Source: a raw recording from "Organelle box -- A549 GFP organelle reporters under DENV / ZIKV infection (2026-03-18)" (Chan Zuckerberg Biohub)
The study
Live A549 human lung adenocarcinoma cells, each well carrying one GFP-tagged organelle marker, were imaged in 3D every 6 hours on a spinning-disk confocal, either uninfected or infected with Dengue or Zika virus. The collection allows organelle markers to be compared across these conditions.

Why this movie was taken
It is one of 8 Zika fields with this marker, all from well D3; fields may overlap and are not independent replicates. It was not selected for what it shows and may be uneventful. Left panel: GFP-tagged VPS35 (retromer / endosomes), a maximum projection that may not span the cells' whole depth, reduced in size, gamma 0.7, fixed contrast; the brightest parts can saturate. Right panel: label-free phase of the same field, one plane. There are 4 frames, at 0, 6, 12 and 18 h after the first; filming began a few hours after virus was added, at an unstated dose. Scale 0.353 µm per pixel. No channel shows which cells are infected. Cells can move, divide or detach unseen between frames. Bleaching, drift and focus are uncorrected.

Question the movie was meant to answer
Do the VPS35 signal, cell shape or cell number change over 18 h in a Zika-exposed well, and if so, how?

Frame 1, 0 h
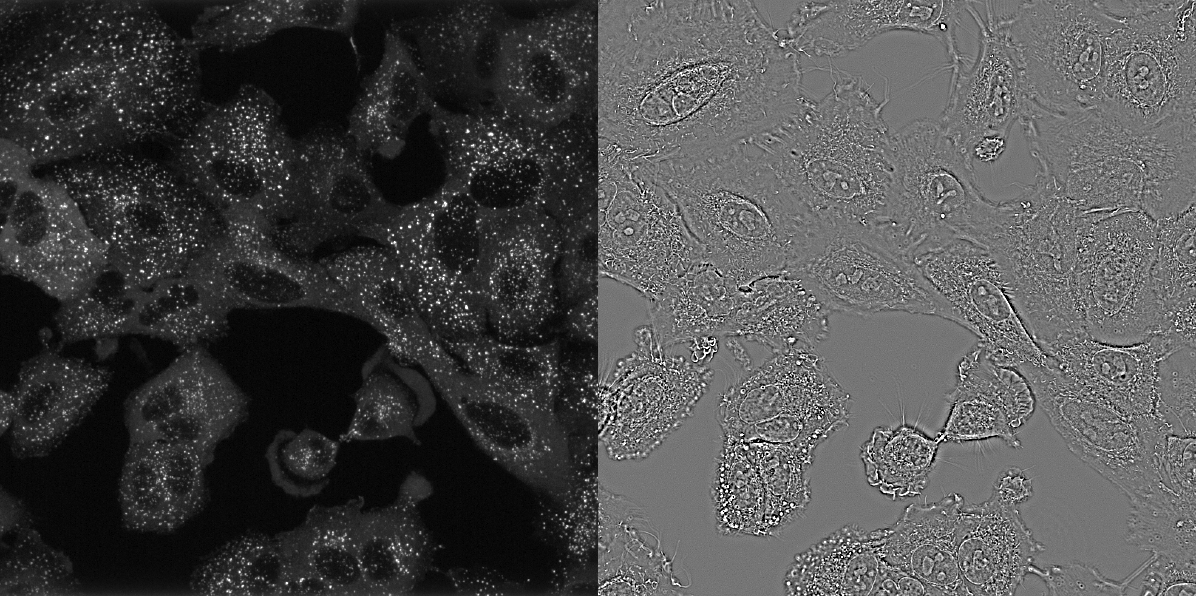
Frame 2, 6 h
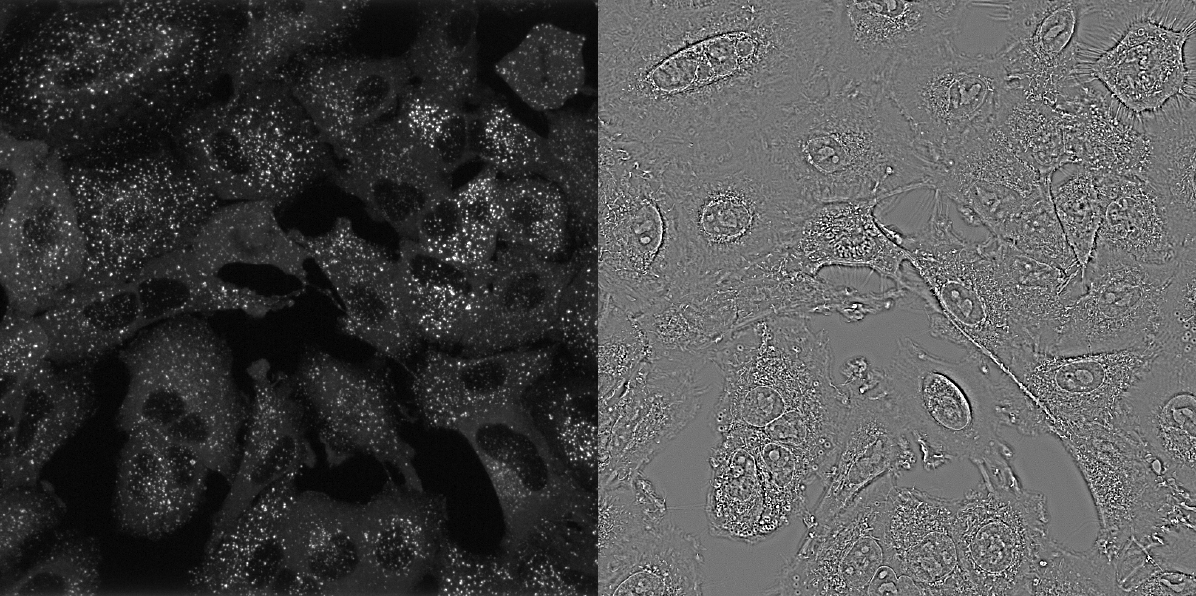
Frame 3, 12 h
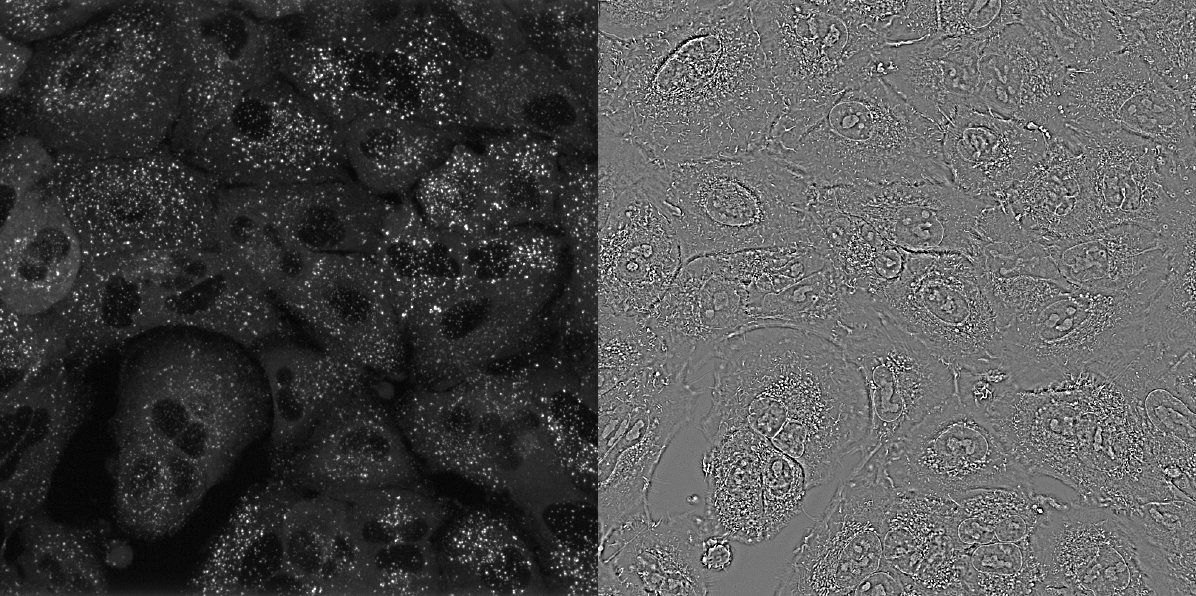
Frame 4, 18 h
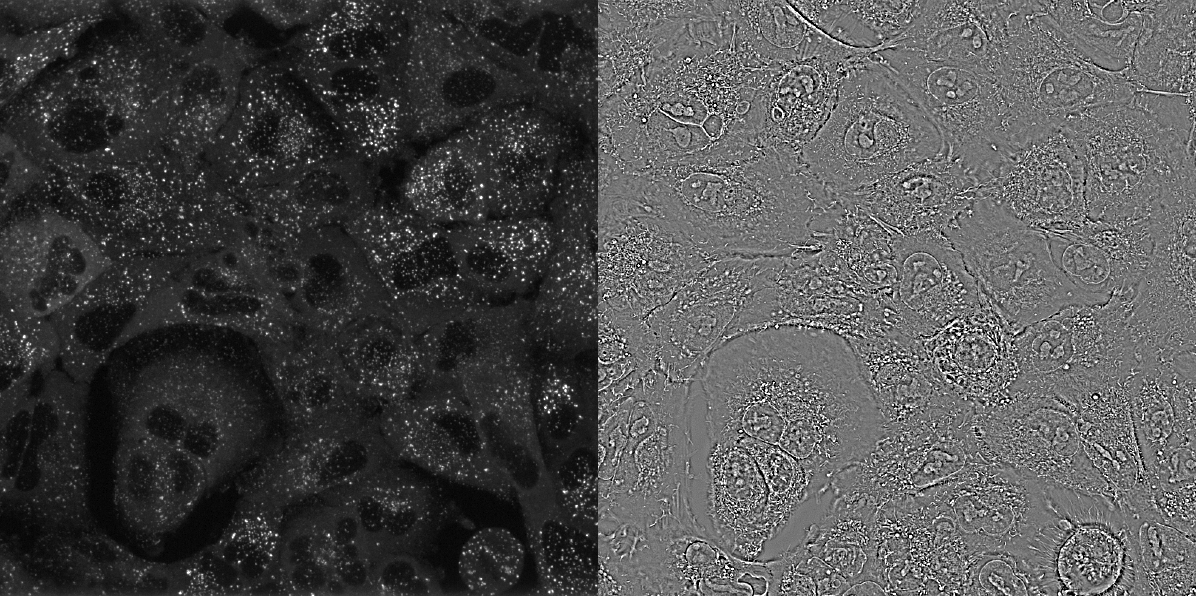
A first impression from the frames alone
Bright retromer puncta thin out while the VPS35 haze holds, unevenly between cells. Seen: bright puncta per cell area fall to about 0.73 of the 0 h value by 18 h, with the haze unchanged, and cells right of centre keep bright puncta. Established: retromer exchanges between endosomes and cytosol and needs Rab7a and Snx3 to dock. Inference: some cells may hold less retromer per endosome or smaller endosomes. A response confined to infected cells would look patchy, but so would clonal expression differences, crowding or cell spreading. The notes record a similar fall in two other fields of this well but not in three uninfected fields, which makes it the main lead, from one well per condition.

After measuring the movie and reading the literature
Endosome spots fade modestly in virus-exposed lung cells
In 4 of 4 virus-exposed fields of lung cells (three Zika, one dengue) the bright dots of an endosome-sorting protein lost about a quarter to a third of their signal per cell area over 18 hours, while 2 of 2 uninfected fields showed no clear fall; with one well per condition and no marker of infected cells, the cause is untested.

Three tests that the claim needs cannot be run here: replicate wells, a marker of infected cells, and a check that the stack covers the same cell depth at each time. The cause is therefore untested.

Retromer (VPS35) cycles between a cytosolic pool, seen as haze, and endosomes, seen as dots. The first reader reported that dots thin out in a Zika-exposed field while haze holds, unevenly between cells. The fall is there but modest. With the display gamma undone, punctate signal per cell area reaches 0.77 of its start by 18 h, with median haze unchanged; six other settings give 0.72-0.79. Dots are about 10% fewer per area and 13% lower in median peak, and equally sharp. Synthetic blur or dimming large enough to cause the whole drop would have shown in dot width or haze.

The direction repeats in 3 of 3 other exposed fields opened, two Zika (0.67, 0.73) and one dengue (0.72), and not clearly in 2 of 2 uninfected fields (1.10, 0.93). So it is not specific to Zika. But after dividing by haze, only one of the four exposed intervals excludes no change, the dengue contrast with uninfected includes no change, and haze fell 7-8% in three exposed fields, so dimming may contribute there. Fields share wells; one well per condition.

Total dot signal per field is nearly flat in three exposed fields and falls in one, while cell area grows; in uninfected fields the total rises with area. One density-matched pair favours a difference beyond crowding, but the main field ends denser than any control, and dengue changes little between 77% and 84% coverage.

The spatial claim fails: loss is lower-left, the centre barely changes, a right-middle tile falls, and uninfected fields are as uneven. A lower-left multinucleate group loses over half its total dot signal while a mid-left cell holds to 12 h. Against reading this as infection, 2 of 3 followed uninfected cells also lose dots relative to haze, one of them in total.

The maximum projection could have produced the effect if depth coverage changed in the exposed wells; averaging over fields could have produced it if the mix of bright and dim cells changed.

I rate a response of some kind to virus exposure at 40%, spreading and cell mix 30%, imaging or handling differences 25%. The nearest opened work is a review listing hepatitis C NS5A recruiting VPS35, the opposite direction in another genus; TBC1D5 overexpression reduces VPS35 puncta without virus. No paper accompanies the record. What is left as new is a description, not a mechanism. Replicate wells with antigen staining and per-cell 3D punctate fraction at matched density would decide.

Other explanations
1. Cell spreading, crowding and a changing mix of bright and dim cells, 30%. For: in the main movie, ZIKV_3 and DENV_5 total puncta per field are nearly flat (963 to 939, 699 to 688, 777 to 753) while area grows; only ZIKV_6 falls clearly (957 to 781). The main movie ends at 95% coverage, which no uninfected field reached (82%). In 2 of 3 followed uninfected cells puncta/haze falls: a spreading cell 0.440 to 0.347 with its total kept (251 to 253), and a cell cut by the image edge 0.297 to 0.187 with its total falling 148 to 101 while total haze rises; the third holds (0.063 to 0.073). Against: uninfected fields fill from 57% and 54% to 82% and their total puncta rise with area (665 to 1069, 700 to 990).
2. Well-level imaging or handling difference, including stack depth, cumulative light and plating, 25%. For: one well each; the uninfected fields have no usable 6 h frame, so focus and light history may differ; the maximum projection may miss part of the depth. Against: punctum width is unchanged. Not testable here.
3. Bleaching or dimming as sole cause, under 5%; as a part cause, possible. Median haze is 1.00 in the main movie but 0.92-0.93 in the other three exposed fields, against 0.96 and 1.00 uninfected. A 10% synthetic dimming gives puncta 0.86 and haze 0.88, so dimming could supply part of the fall in those three fields, not in the main one.
4. Defocus, under 5%: width unchanged.
5. Patchiness marks infected cells: not supported.

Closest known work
Nearest opened: PMC7970000 (opened by passages), a review whose table lists hepatitis C NS5A binding VPS35 and recruiting retromer to promote replication (Yin 2016), and other pathogen proteins that inhibit retromer. Same: a Flaviviridae member acting on VPS35. Differs: another genus, recruitment rather than loss, no time course; the passages read do not mention Zika or dengue.
PMC6031384 (opened by passages): retromer needs Rab7a and Snx3 for recruitment; TBC1D5 overexpression reduces punctate VPS35 and VPS26. Same: fewer retromer puncta. Differs: no virus.
PMC6500006 (opened by passages): Zika fuses in late endosomes, capsid overlapping Rab7 at 10-15 min. Differs: minutes of entry; no VPS35 in the passages read.
PMC13694701 (abstract opening only): influenza A entry, WASH and VPS35.
PMC11578589 (abstract opening only): Zika replication organelles through IGF2BP2.
Yin 2016 itself was not found. Left as new: only the description of a modest fall in VPS35 puncta over 18 h in 4 exposed fields. Searches 17, 18, 22, 23, 28 and 33 gave no such time course; the search covers openly licensed titles and abstracts only.

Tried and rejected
First synthetic and sensitivity script returned no output; it was split and rerun. Automatic nuclear counts take gaps between cells for nuclei, so per-nucleus values were dropped. Phase sharpness showed no consistent trend across movies (it fell in ZIKV_3) and was not used as a focus test for GFP. Background noise rose in two ZIKV_6 frames (3.34, 4.11 against about 2.6), cause unknown. The spatial-patch reading was rejected because controls are equally uneven. Hand outlines are approximate and their sensitivity was not tested. The depth of the stacks cannot be tested on a maximum projection. Folders other3 and other10 were on disk but were not among the five movies opened and were not used. ZIKV_4, two DENV fields and uninfected2_1 were therefore not checked.

